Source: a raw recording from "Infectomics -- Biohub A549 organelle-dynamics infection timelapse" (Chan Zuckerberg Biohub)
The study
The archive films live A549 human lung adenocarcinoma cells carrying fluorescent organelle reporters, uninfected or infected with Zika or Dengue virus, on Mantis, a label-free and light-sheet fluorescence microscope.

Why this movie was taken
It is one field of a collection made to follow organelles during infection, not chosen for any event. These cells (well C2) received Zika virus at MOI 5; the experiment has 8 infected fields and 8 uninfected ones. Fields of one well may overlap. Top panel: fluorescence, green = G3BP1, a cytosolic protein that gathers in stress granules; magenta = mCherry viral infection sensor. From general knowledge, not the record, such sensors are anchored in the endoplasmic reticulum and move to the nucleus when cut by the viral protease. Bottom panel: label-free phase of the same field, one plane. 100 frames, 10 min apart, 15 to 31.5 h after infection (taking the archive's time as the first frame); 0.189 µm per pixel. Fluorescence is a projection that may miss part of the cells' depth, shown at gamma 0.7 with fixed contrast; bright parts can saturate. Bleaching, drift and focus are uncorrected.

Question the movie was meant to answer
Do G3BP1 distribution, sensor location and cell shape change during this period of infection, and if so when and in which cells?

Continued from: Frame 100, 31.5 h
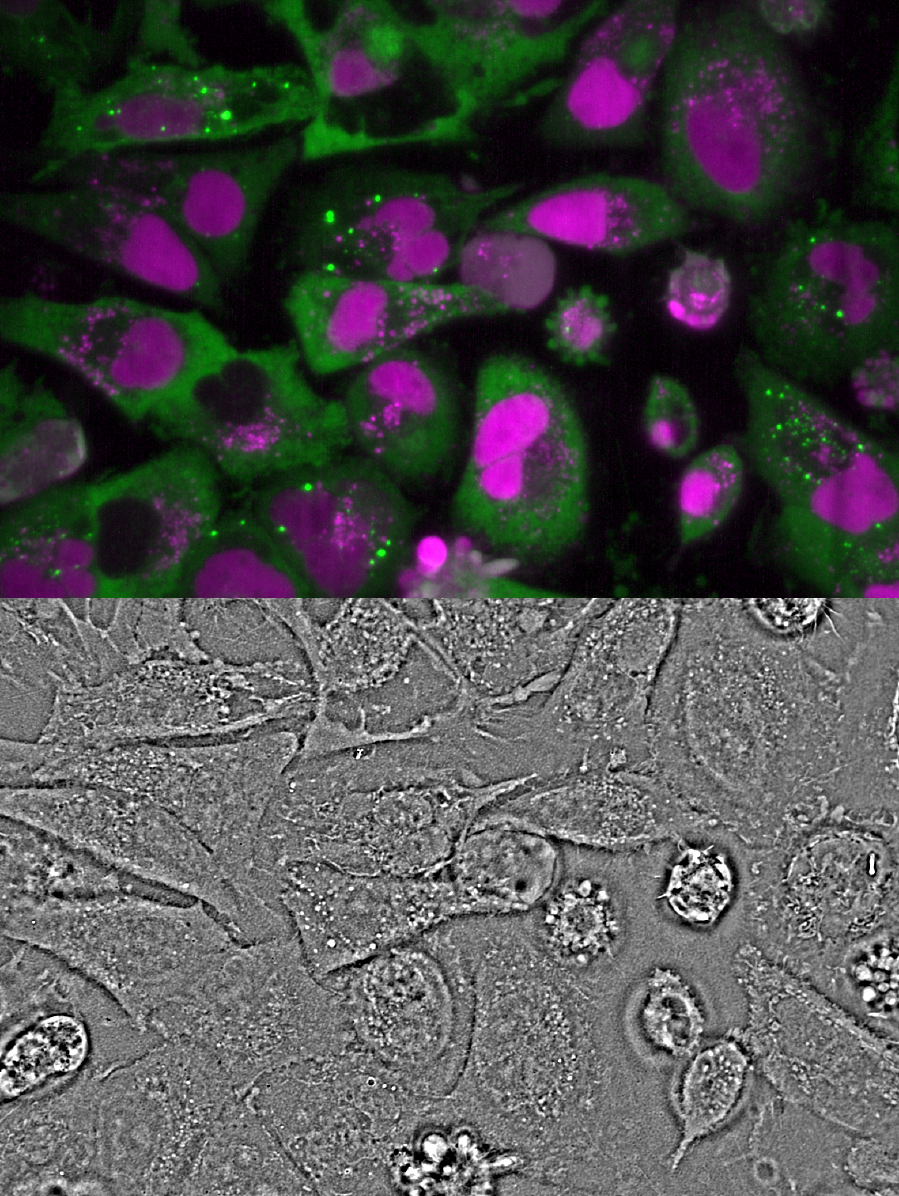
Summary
Zika replicates on the endoplasmic reticulum, where its protease should release the sensor's mCherry into the nucleus. Many nuclei in this A549 sheet already hold mCherry at 15 h. Others fill during filming without dividing: an adjacent pair left of centre between about 16 and 21 h, and a large upper-right cell from about 27.5 h. Only the lower-left cell that divides by 21.0 h, and its daughters, clearly stay dark throughout.

Sensor-positive cells still divide (15.8, 19.8, 23.0, 24.5 and 26.8 h, and probably at two field edges). Their nuclear mCherry disperses when the envelope opens and generally returns afterwards. From 15.3 h, individual cells gather G3BP1 into foci, probably stress granules formed when translation initiation stalls. The foci multiply, coarsen, dissolve and sometimes return.

From about 17 h, and more widely from 22 h, vacuole-like spaces open in several cells and often close again. One left-edge cell probably dies at 26.2 h. From 28.5 h more cells shrink, bleb or fragment, probably by apoptosis. At 31.5 h most remaining cells are still spread, and the sheet has gaps.

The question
The movie answers largely yes, cell by cell. G3BP1 redistributes at the bottom edge from 15.3 h, left of centre at 16.3 and again at 21.2 h, in two right-edge cells (one from 18.0 h intermittently, the other from 22.7 h to the end), in the upper left from 19.2 h, and later elsewhere. Bright foci in the field rise several-fold after about 23 h. Sensor relocation is caught in the late-filling cells; other changes follow mitosis or death. Shape changes are mitotic rounding, reversible swelling, and collapse mainly from 28.5 h.

Two uninfected fields keep mCherry out of nuclei and show few focus-like spots throughout, with no comparable rise; in the sampled frames they lack this wave of collapse, although one late cell is rounded and vacuolated. Other infected fields gain foci too. Infection is therefore the likely cause, though fields of one well are not independent. Nuclear mCherry still predicts neither foci nor death in a given cell. Focal-depth changes, as at 24.3 h, limit G3BP1 readings.

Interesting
1. In five cells, foci appear as, or shortly after, swelling or retraction spaces begin to close (upper left 19.2 h, left of centre 21.2 h, two right-edge cells 22.7 and 23.3 h, bottom edge 25.2 h). A volume or osmotic stress might trigger condensation. I am fairly sure of the order; cause is open, since three cells formed foci without swelling and some swollen cells formed none. Test with volume, membrane and fluid-uptake markers in three dimensions, and mild osmotic shifts in uninfected cells.

2. G3BP1 foci clear and reform left of centre (16.3, 18.5, 21.2 h) and at the bottom edge (15.3, 16.8, 17.2 h). PKR–GADD34 feedback is possible: Zika raises PKR-dependent eIF2α phosphorylation in A549 cells, yet without bulk translation arrest (PMC10653888), so foci need not mean a full block. I am fairly sure of the cycling and unsure of the mechanism. Test with a translation reporter, PKR inhibition and GADD34 depletion.

3. Both daughters of the 23.0 h division die (28.5 and 31.0 h), as does one from 15.8 h, while those of the 19.8 and 26.8 h divisions survive. Sisters might inherit similar viral load, or mitosis might sensitise cells; but cells not seen to divide also die. Confidence is low. Test with lineage tracking in infected and uninfected fields and a caspase reporter.

